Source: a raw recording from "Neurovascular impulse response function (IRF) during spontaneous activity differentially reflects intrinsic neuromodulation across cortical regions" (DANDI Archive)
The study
The authors image the dorsal cortex of awake, head-fixed mice during spontaneous activity, recording neuronal calcium, a neuromodulator (norepinephrine or acetylcholine) and hemoglobin together, to ask whether the coupling between neuronal activity and blood vessels depends on neuromodulation and arousal, and differs across regions.

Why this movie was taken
It is one of many such recordings, not chosen for what it shows; it may be uneventful. Male Thy1-jRGECO1a mouse, 111 days old, no stimulus. One hemisphere, front up, midline at right; single cells are not resolved. Panels, left to right, brighter meaning more: calcium (jRGECO1a), acetylcholine (GRAB-ACh), total hemoglobin (blood volume), deoxyhemoglobin. All are processed changes from baseline with fixed grey scales, lightly smoothed, black outside the brain mask. 188 frames, 0 to 37.4 s, about 0.2 s apart, each averaging two 10 Hz frames, from the half of the run where pupil size varies most. Separate traces: whisking is raised at about 4.5-12 s; the pupil is widest at about 10.5-12 s. Motion and bleaching were not corrected for this clip. Vessel outlines or dimming in panels 1-2 can be artefacts; ruler-straight lines are not tissue. Scale not recorded.

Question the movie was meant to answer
How do calcium, acetylcholine and hemoglobin signals vary over time and across the cortex, and do they change together or with pupil and whisking?

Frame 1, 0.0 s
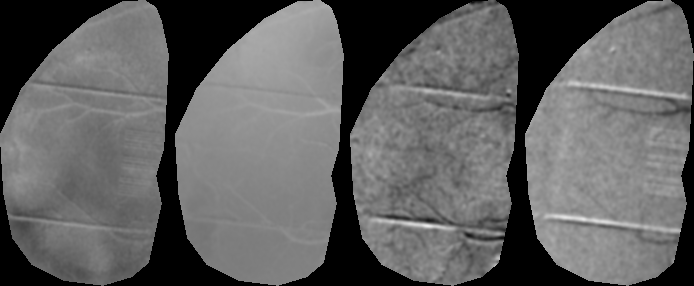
The mouse's dorsal cortex is a sheet of excitatory neurons fed by surface arteries, penetrating arterioles and capillaries, and drained by veins. In Thy1 mice jRGECO1a is carried mainly by pyramidal cells (PMC6181368), so its signal reports pooled spiking and dendritic calcium. GRAB-ACh reports acetylcholine released by basal forebrain axons, which are known to be more active during arousal and whisking (PMC10238096). Active neurons, interneurons and astrocytes relax arteriolar smooth muscle; in other work blood volume rises about a second or so later, and the oversupply of oxygenated blood washes out deoxyhemoglobin. Acetylcholine could alter that coupling by changing neuronal firing or by acting on vessels, and the recording tests whether the three signals move together.

At this moment the cortex seems close to baseline, before the whisking bout. Calcium is modestly uneven, highest along the lateral margin, probably lateral somatosensory cortex, and lowest posterolaterally and posteromedially, so weak local activity is present. Blood volume is also about 0.3 µM higher along the lateral margin than in central cortex, but one frame cannot show whether that activity drew it there. Acetylcholine is nearly uniform, with only a slight frontal excess. The branching vessels in the fluorescence panels probably reflect absorption or motion rather than neuronal signal. One frame cannot establish any lag between the signals.

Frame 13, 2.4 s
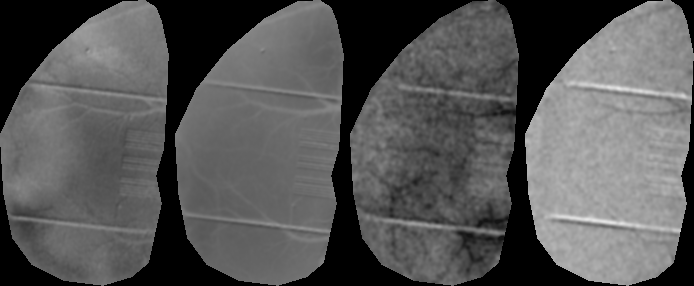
The cortex is losing blood volume before the whisking bout: total hemoglobin falls progressively from about 0.6 s, most in the central and posteromedial cortex and along the larger vessels there, while deoxyhemoglobin rises almost uniformly by nearly 1 µM. Less blood with more deoxyhemoglobin suggests reduced arterial inflow, probably because arterioles are narrowing or relaxing back from an earlier dilation, so washout slows while neurons keep consuming oxygen. The drop persists across frames, unlike the brief vessel-edge contrast at 1.2 s, which is probably motion.

Acetylcholine drifts down across the whole hemisphere by about 8% dF/F and loses its slight frontal excess, consistent with waning basal forebrain release, although bleaching could contribute. Calcium slips by only about 1% in the first 0.8 s and then wavers: activity waxes and wanes in lateral, probably somatosensory, cortex, and a frontal patch strengthens by 2.4 s. Blood volume and acetylcholine therefore decline together here while local neuronal activity largely follows its own pattern; a shared fall in arousal is possible, but the blood could also reflect activity before the clip began.

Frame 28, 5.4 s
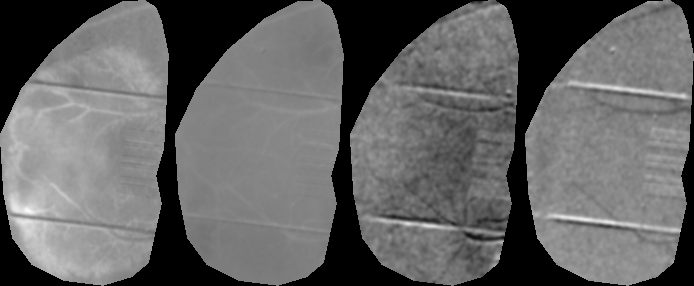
The cortex switches into an active state as whisking begins. Frontolateral neurons fire a brief burst at 3.8 s. At 4.4 s calcium rises in a posterolateral patch that had been among the least active areas. By 4.8 s it has risen in lateral, probably whisker somatosensory, cortex, and by 5.4 s it covers most of the hemisphere, including a frontal band that is probably motor cortex. Whisker feedback and motor commands could drive the local peaks, and arousal the broad rise. The sharp vessel outlines probably reflect movement or absorption.

Acetylcholine falls until 4.2 s and turns upward at 4.4 s, together with the first posterolateral calcium rise, then climbs about 10% dF/F by 5.4 s over the whole hemisphere, as expected if diffuse basal forebrain axons were recruited; this reversal argues against bleaching alone. Because the two sensors respond at different speeds, the matching onsets do not show whether neurons or cholinergic axons moved first.

Deoxyhemoglobin drops across the cortex by 5.4 s, while blood volume recovers only partly and stays low centrally. Faster arterial inflow is probably beginning to wash out deoxygenated blood before much volume accumulates.

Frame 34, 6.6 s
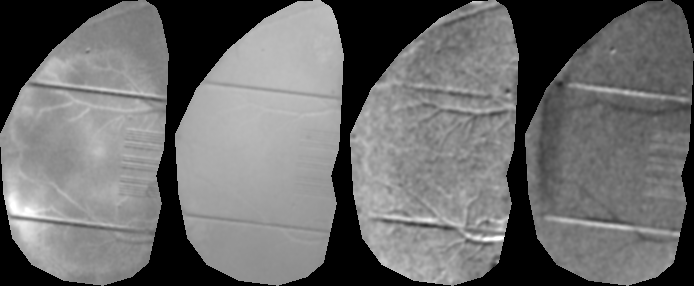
The blood supply now catches up with the neurons. Calcium peaks at about 5.8-6.0 s, in a frontal band and around the lateral and posterior cortex, then subsides unevenly: frontal activity fades by 6.4 s and lateral-central cortex quiets, while the posterolateral patch stays strongly active. The initial broad burst therefore gives way to more local firing although whisking continues.

Acetylcholine keeps climbing across the hemisphere as calcium falls, somewhat more frontally than posteriorly, so basal forebrain release, or the slower GRAB-ACh signal reporting it, outlasts the neuronal peak.

Blood volume stays low centrally until 6.0 s, then rises quickly across the hemisphere by 6.6 s, about 2 s after calcium began rising. Branching surface vessels also gain signal, as expected if arteries dilate, though motion sharpens their edges. Deoxyhemoglobin falls most clearly at 6.4-6.6 s, so inflow probably now exceeds oxygen use. It wavered before this, so the washout I described at 5.4 s was not yet sustained. Since the start of whisking, blood volume has risen by 1 µM or more in posterolateral, posterior and central cortex but only about half as much frontally. That pattern follows where calcium rose most, and runs against acetylcholine, which is higher frontally, so local neuronal activity is the likelier guide to where blood goes.

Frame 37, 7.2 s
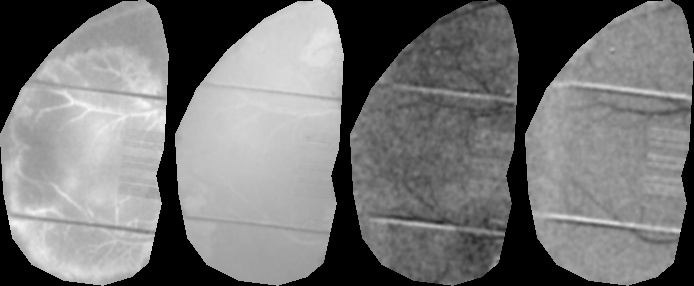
The cortex enters a second wave of activity. Calcium rises abruptly at 6.8 s in central and medial cortex, possibly limb, trunk and parietal areas. By 7.0-7.2 s it also rises in posterior, probably visual, cortex and along a frontal arc, while the frontal pole and a lateral-central patch stay quieter. This selective spread suggests that neurons are recruited by wider body movement or rising arousal as whisking continues, although the vessel branches standing out probably reflect motion or altered absorption.

Acetylcholine climbs further across the hemisphere, with a frontomedial patch now highest, as expected if basal forebrain release is still building.

Blood volume instead falls everywhere from 6.8 s to well below its 6.6 s level, and deoxyhemoglobin jumps up. Arteriolar dilation rarely reverses this fast everywhere at once, and vessel edges flip contrast, so motion probably exaggerated the peak at 6.6 s, or movement briefly pushed blood out. Central, posteromedial and posterolateral cortex, where the first burst was strong, nevertheless keep about 0.5 µM more blood than before whisking, while frontal cortex keeps none. A local vascular response to the first burst is therefore plausible beneath the hemisphere-wide drop.

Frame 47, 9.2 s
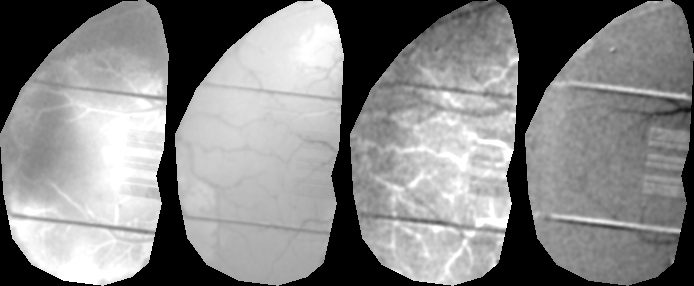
The cortex now opens its arterial supply. From 7.8 s total hemoglobin rises in a medial surface branch, then from 8.6 to 9.2 s along a connected network and in the tissue between, where hemisphere-wide volume gains about 1.5 µM. This growth over successive frames, with the same vessels darkening acetylcholine fluorescence as their blood absorbs more light, fits arteries dilating and feeding capillaries; motion alone would not explain it. Separate trunks, probably veins, lose signal most at 8.2 s, perhaps by compression during movement. Deoxyhemoglobin dips sharply at 8.0-8.2 s, rebounds, then falls again by 9.2 s, so sustained washout is unproven.

Calcium surges centrally and frontally at 8.2 s, fades, then concentrates in medial and posterior cortex by 9.2 s. The broad dilation starts nearly 2 s after the 6.8 s wave began, and the first burst may also contribute.

Acetylcholine reaches a first peak at 8.4 s, highest frontomedially, then slips by about 3% dF/F by 9.2 s. It slips most where blood is arriving, so absorption by that blood probably exaggerates the loss. Central and posterior cortex gain the most blood and frontal cortex the least, so the dilation follows calcium rather than acetylcholine's frontal peak.

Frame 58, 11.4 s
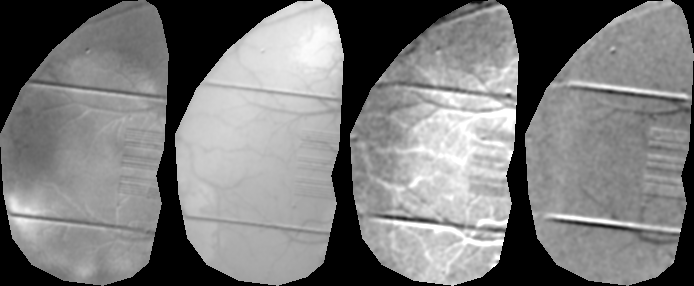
The cortex fires one more strong wave and then quiets, while its blood supply stays open. Medial calcium fades by 9.6 s and posterior calcium by about 10.0 s, when a compact central focus, probably limb, trunk or whisker somatosensory cortex, lights up and persists to 10.6 s, as central and frontomedial neurons surge around it. Lateral cortex stays quiet, so sensory and motor circuits are probably recruited selectively. By 11.0 s activity has roughly halved, leaving a posterolateral patch clear at 11.4 s.

Acetylcholine holds a plateau and peaks again near 10.6 s, as high as at 8.4 s, with frontomedial cortex at the top of the display range while the separate pupil trace nears its widest. It then falls by about a quarter by 11.4 s, more slowly than calcium.

The arterial network stays full throughout. Its contrast against the tissue barely changes from 9.2 to 11.0 s although displacement reverses direction in between, so sustained dilation explains it better than motion does. Blood volume is highest in central and medial tissue, apart from a brief dip at 10.4 s. Deoxyhemoglobin falls sharply to a minimum at 10.2 s, including along probable veins, consistent with washout, but rebounds by 11.0 s. That speed suggests movement contributed, so the drop's size is not a reliable measure of oxygen delivery.

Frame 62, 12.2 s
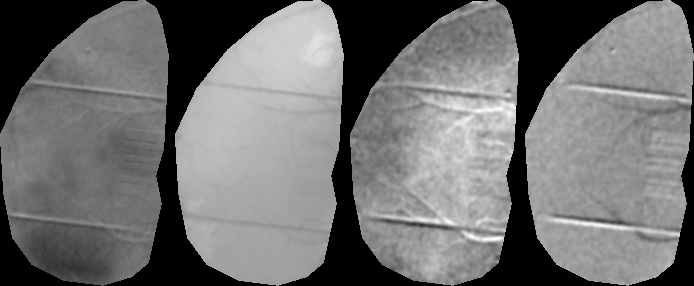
The cortex falls quiet as whisking ends. Central neurons fire briefly at 11.6 s, then the posterolateral patch fades by 12.0 s and calcium in posterior, probably visual, cortex drops below its surroundings by 12.2 s. The wave's end probably combines lost movement-related drive with local inhibition or a post-burst pause in firing, plus jRGECO1a's own decay.

Acetylcholine stays high everywhere but eases, mainly frontally, so release or slow sensor decay outlasts the firing. In other work basal forebrain axons return to baseline within 1-2 s of stillness (PMC10238096).

The arterial supply begins to close. The bright arterial branches fade progressively to 12.2 s, their shadows in acetylcholine fluorescence weaken with them, and from 11.8 s blood volume falls across the hemisphere, though it remains raised in central and medial tissue. The branches had kept their contrast through several reversals of displacement, so this smooth fading probably marks arteries narrowing back rather than motion subsiding. It starts within about 1 s of the last broad calcium wave collapsing. Medial vessels, probably draining veins, carry less deoxyhemoglobin than the tissue from 11.8 s, even at 12.0 s when displacement seems smallest, consistent with washout from the preceding dilation, although deoxyhemoglobin in the surrounding tissue is already rising.

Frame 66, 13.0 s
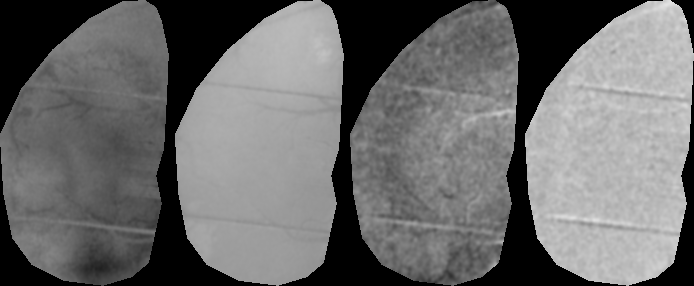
The cortex's blood supply keeps retreating after the movement-related firing ends. Blood volume goes on falling in central and medial tissue, until by 12.8-13.0 s only a weak excess remains there, while deoxyhemoglobin climbs across the hemisphere and passes its baseline at about 12.4 s. Arterioles are probably constricting back, so slower inflow no longer flushes out the deoxyhemoglobin that oxygen use produces. The fall continues smoothly while displacement swings and before it eases at 12.8 s, so motion alone is unlikely to explain it. The low-deoxyhemoglobin medial vessels vanish as the tissue's deoxyhemoglobin rises, as expected once fresh inflow stops reaching the veins, although easing displacement could also hide them.

Posterolateral neurons fire a local burst, building from 12.4 s to a peak at 12.8 s alongside a small frontolateral patch, and both subside by 13.0 s, leaving posterior cortex low again. Brief visual-area activity without whisking is possible.

Acetylcholine declines everywhere and its frontomedial excess shrinks, consistent with waning basal forebrain drive. It now falls together with blood volume, though shared arousal could explain both.

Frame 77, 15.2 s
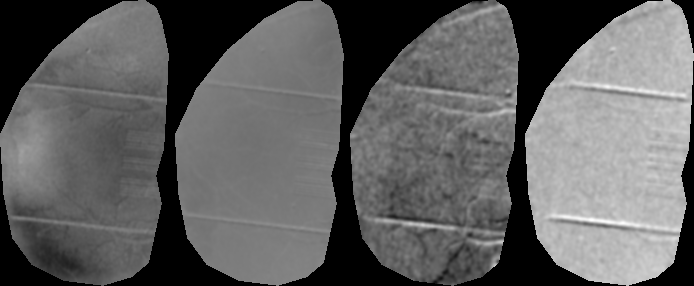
The cortex settles out of its aroused state, and local activity with local blood supply replaces the broad waves. Acetylcholine falls steadily across the hemisphere, and the frontomedial area that had been highest ends slightly below its surroundings. That reversal points to waning basal forebrain release and breakdown by cholinesterase, with sensor decay setting part of the pace, rather than bleaching alone.

Posterior and posterolateral neurons fire briefly at 13.8 s and are quiet by 14.0 s. Lateral neurons, probably somatosensory, instead build from 14.4 s to a modest patch at 15.2 s, while posterolateral cortex drops low. With whisking over, this is probably spontaneous; in other work, low cholinergic tone favours such slow, synchronized activity.

Posterolateral cortex gains blood from 13.0 s and by 13.4-13.6 s holds nearly 0.5 µM more than the rest of the hemisphere, with slightly less deoxyhemoglobin. This comes about 0.7 s after its burst at 12.8 s, so local dilation is likely there. Elsewhere blood volume drifts lower and deoxyhemoglobin stays high, fitting reduced inflow. Some posterior branching vessels stay low in blood even at 13.8 and 14.8 s, when displacement artefacts nearly vanish from the hemoglobin signals, so narrowing there, or emptying veins, is plausible. The lateral patch has no clear blood response yet, though little time has passed.

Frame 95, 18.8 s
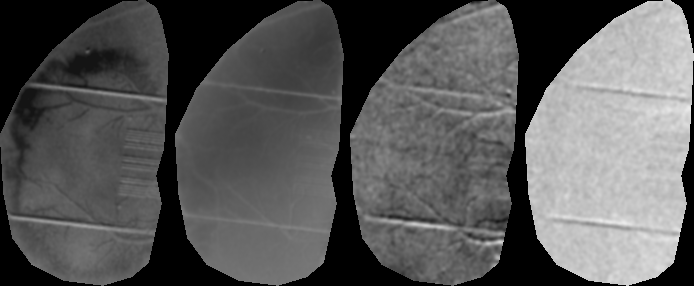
The cortex drops into a low-cholinergic state in which frontal and lateral neurons alternate between shared firing and shared silence, while posterior neurons keep their own rhythm. Lateral, probably somatosensory, activity spreads forward at 15.6-15.8 s. At 17.0-17.2 s anterior lateral and frontomedial neurons fire a stronger burst while posterolateral cortex is deeply quiet. The frontal arc and lateral margin then dim at 17.6 s, refill at 18.2 s with a frontomedial focus, dip again at 18.4 s and fall far lower at 18.8 s. Such swings, too fast for blood, probably reflect up and down states: recurrent excitation sustains firing until adaptation and inhibition silence the network. Vessels may shape the margins of the dark zones.

Acetylcholine keeps falling, now lowest in frontal and central cortex and higher posteriorly, so the regions with the strongest swings have also lost the most signal. In other work, low cholinergic tone permits this synchrony.

Deoxyhemoglobin rises to a peak at about 16.4 s, as blood volume dips, then eases but stays high, so inflow is probably weakest around then. Blood volume shows no strong lasting patch matching the lateral or frontal bursts. The dark posterior vessels largely disappear by 17.0-17.6 s, so any narrowing there was not sustained.

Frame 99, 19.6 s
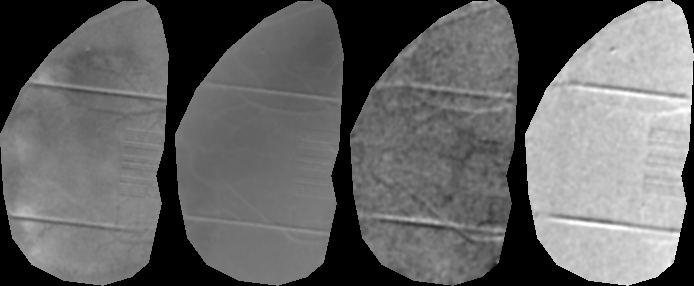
Cortical neurons leave their shared silence, and a pulse of acetylcholine accompanies their return. The silence first deepens: at 19.0 s calcium in the frontal arc reaches the bottom of the display scale and the quiet zone spreads to the frontolateral edge. Frontolateral neurons resume firing at 19.2 s while the lateral margin is still low, and peak at 19.4 s as lateral-central and central cortex refill and posterolateral cortex stays quiet. By 19.6 s the strongest activity is posterolateral, posteromedial and lateral, and frontal cortex is weakening again. This front-to-back order fits a travelling up state, probably carried by recurrent excitation as inhibition and adaptation wear off, and strengthens my earlier reading.

Acetylcholine is at its lowest so far at 19.2 s, then jumps by about 6% dF/F across the hemisphere by 19.6 s, most in frontal cortex. It keeps rising frontally while frontal calcium is already falling, so crosstalk from the calcium signal is unlikely. A brief burst of basal forebrain release, perhaps a short arousal, is more likely; the whisking trace is slightly raised in the interval starting at 19.5 s.

Blood volume and deoxyhemoglobin barely change, so neither yet follows the wave or the acetylcholine pulse. Too little time has passed for a vascular response.

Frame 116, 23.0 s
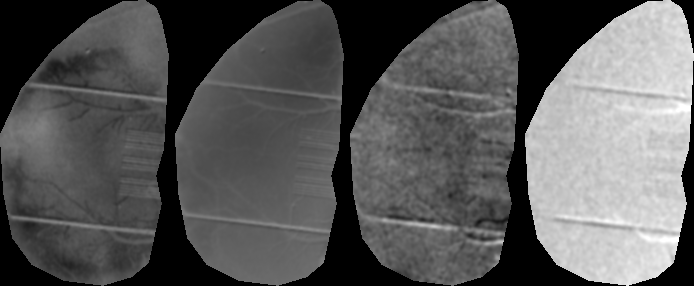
The acetylcholine pulse passes, and cortical regions fall silent in turn. Acetylcholine reaches about 9% dF/F above its trough at 20.0 s, then decays over the next 3 s almost to where it began, lowest frontally, consistent with a brief burst of basal forebrain release followed by clearance and sensor decay.

Posterior, probably visual, neurons quiet by 20.2 s and reach their deepest silence posterolaterally at 21.2 s, while lateral, probably somatosensory, neurons fire at 20.6-20.8 s and recruit a frontal focus and frontomedial cortex. Posterior activity partly recovers by 21.8 s as lateral firing weakens. Anterior lateral neurons then drop out at 22.0 s and frontolateral neurons by 22.4 s, into a deep silence that lasts to 23.0 s, while the lateral patch refills from 22.8 s. Local up and down states, each ended by adaptation and inhibition, fit this order; the ragged frontal edge probably also follows vessels.

Lateral cortex gains about 0.2 µM of blood relative to the rest of the hemisphere within about 0.5 s of the 20.6-20.8 s firing and keeps it, a faint response near the limit of what can be seen. Deoxyhemoglobin dips slightly around 20.8 s, then climbs again across the hemisphere by 22.8 s as blood volume sags, so inflow probably wanes with acetylcholine.

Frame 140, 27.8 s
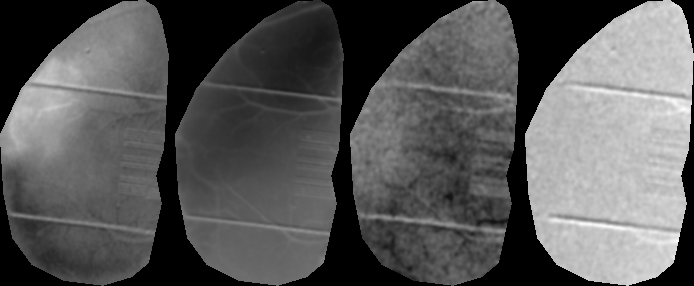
Cortical neurons swing between deeper silence and stronger local firing, and local blood supply follows. Frontolateral neurons fire a burst at 23.4 s that is over by 23.6 s, which jRGECO1a can follow because its half-decay in Thy1 lines is 110-180 ms (PMC6181368). Frontolateral silence then spreads along the anterior lateral margin at 24.6 s, reaching the bottom of the display scale, while neighbouring lateral-central neurons fire. By 25.4 s a strong patch occupies lateral, probably somatosensory, cortex. It fades by 26.2 s, lateral cortex fires again at 26.8-27.4 s, and at 27.6-27.8 s the formerly silent frontolateral and anterior lateral neurons fire most, as expected when adaptation wears off and recurrent excitation restarts an up state.

Acetylcholine falls further, most steeply in frontal cortex, consistent with waning basal forebrain release. It is lowest there even as nearby calcium surges at 27.8 s.

Frontolateral cortex gains about 0.3 µM of blood relative to the hemisphere by 24.4 s, after its burst, then loses it again through its long silence. Lateral cortex gains about 0.4 µM and loses about 0.3 µM more deoxyhemoglobin than the rest between 25.6 and 26.8 s, starting within about 1 s of the lateral burst. More blood with less deoxyhemoglobin in the same place fits local arteriolar dilation and washout.

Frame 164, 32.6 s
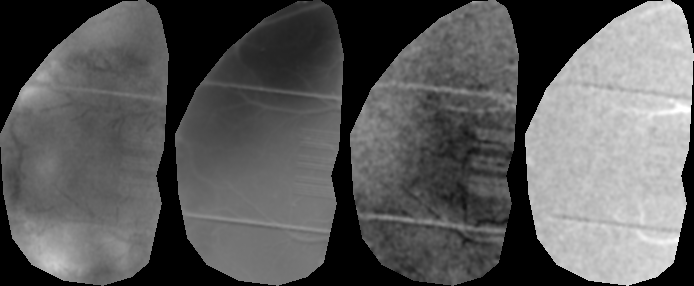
Frontolateral cortex now shows the clearest local blood response. Its neurons fire repeatedly from 27.8 to 28.8 s and again, most strongly, at 29.8 s. Between 27.6 and 29.4 s blood volume there rises by about 1.5 µM, about 1 µM more than in the rest of the hemisphere, while deoxyhemoglobin drops about 0.6 µM further than elsewhere. The rise is smooth, confined to frontal cortex and about 1 s behind the firing, so arteriolar dilation with washout explains it better than motion. The local excess fades after frontolateral calcium falls to the display floor at 30.6-31.2 s.

Elsewhere cortical neurons keep cycling, as expected of regional up and down states. Lateral-central neurons, probably somatosensory, fire at 30.8 s, most cortex quiets at 31.8 s, lateral cortex fires a strong burst at 32.0-32.2 s, and activity passes to posterior and posterolateral cortex at 32.4 s.

Acetylcholine reaches its low at 30-32.2 s, deepest frontally, then rises about 6% dF/F across the hemisphere by 32.6 s, more in central and medial cortex than frontally. It starts as the calcium wave reaches posterior cortex, so a new pulse of basal forebrain release is plausible.

Blood volume sinks across the hemisphere to its lowest at 32.0 s, most in central cortex, and medial vessels, probably veins, gain deoxyhemoglobin, consistent with slow inflow there and continued oxygen extraction.

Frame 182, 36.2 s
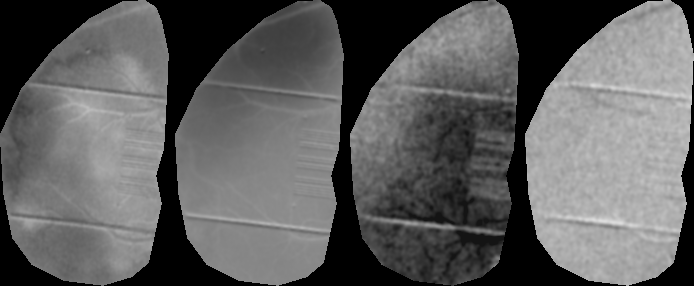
Posterior cortex receives its own blood response while acetylcholine pulses twice. About 1 s after the posterior burst at 32.4-32.6 s, arterial branches there fill with blood at 33.4-34.0 s and posterolateral volume rises by almost 1 µM; it falls again as posterior, probably visual, neurons go quiet. Central cortex, which stays inactive, remains low in blood throughout. Local arteriolar dilation is the likely cause.

Frontolateral and lateral, probably somatosensory, neurons are active from 33.4 to 34.8 s, with a frontomedial focus at 33.2 s. Posterior calcium drops to near the display floor at 35.6 s, frontomedial neurons fire briefly at 35.8 s, and at 36.2 s central and medial neurons fire as posterior calcium recovers and the lateral margin quiets. This central-medial recruitment resembles the movement-related wave at 6.8 s, so renewed movement or arousal is possible, though a spontaneous up state is too.

Acetylcholine rises to a peak at 33.6 s with no clear whisking in the trace, decays until 35.8 s, then jumps by about 8% dF/F by 36.2 s, with frontal cortex now sharing most in the rise. Brief bursts of basal forebrain release fit these pulses.

Deoxyhemoglobin falls by nearly 1 µM by 34.0 s, clearing the medial vessels, and partly rebounds by 35.2 s, consistent with transient inflow after the first pulse. Blood volume and deoxyhemoglobin both drop at 36.2 s, too soon for neurovascular dilation; displacement or blood leaving veins could explain it.

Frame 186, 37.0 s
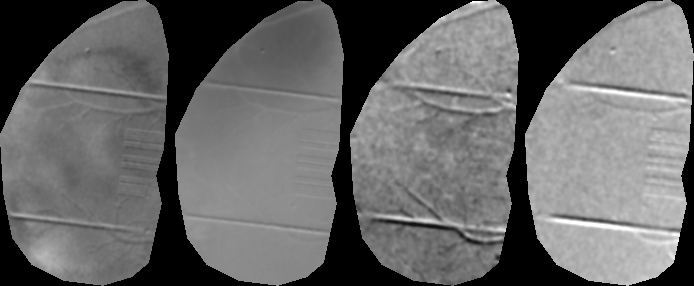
Central cortex gains blood after firing, while the second acetylcholine pulse reaches its top. Acetylcholine rises from 36.2 to 36.8 s across the hemisphere, although frontal cortex stays lowest, and has begun to ease by 37.0 s. Because the rise continues over several frames, a burst of basal forebrain release is better supported than it was from one step at 36.2 s.

Central neurons fire again at 36.6 s, then quiet by 36.8-37.0 s. By 37.0 s posterolateral and anterior lateral neurons are most active and a frontomedial arc has dropped low, so the wave gives way to local firing, probably as adaptation and inhibition end it.

Central and posteromedial tissue refills by more than 1 µM from 36.2 to 37.0 s, more than any other region, and the regional deficit is nearly gone. These are the areas that fired at 36.2-36.6 s, so early arteriolar dilation is likely to contribute, but part may be recovery from a movement-related loss: displacement strengthens at the same time, giving vessels paired edges. Deoxyhemoglobin falls only slightly by 37.0 s, so washout by fresh arterial blood is not yet clear.

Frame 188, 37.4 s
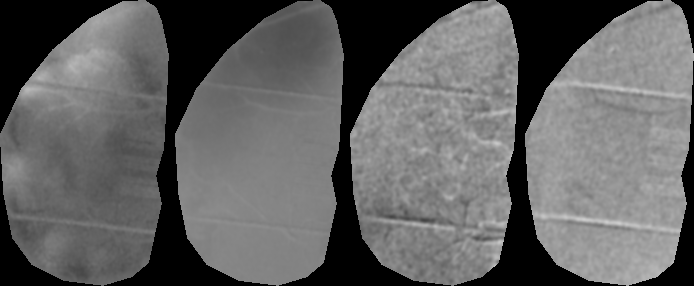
The cortex's blood supply is probably opening, while firing moves back to frontolateral cortex. Blood volume evens out as the remaining posterior deficit fills, thin medial branches gain blood at 37.2 and 37.4 s, and deoxyhemoglobin falls by about 0.8 µM across the hemisphere, a little more in central cortex. More blood with less deoxyhemoglobin is what arteriolar dilation and washout would produce, about 1 s after the central-medial activity at 36.2-36.6 s, and central tissue has gained most. Displacement eases and then reverses over the same frames, however, and the clip ends before persistence can be tested.

Posterolateral neurons quiet by 37.2 s as a frontolateral focus fires and adjacent posterior cortex drops low. By 37.4 s activity spreads along the anterior lateral margin and a lateral, probably somatosensory, patch, leaving central and medial cortex quiet, so regional up and down states probably continue.

Acetylcholine keeps easing, by about 2% dF/F, with frontal cortex still lowest, so this was another brief pulse rather than a growing return of arousal.

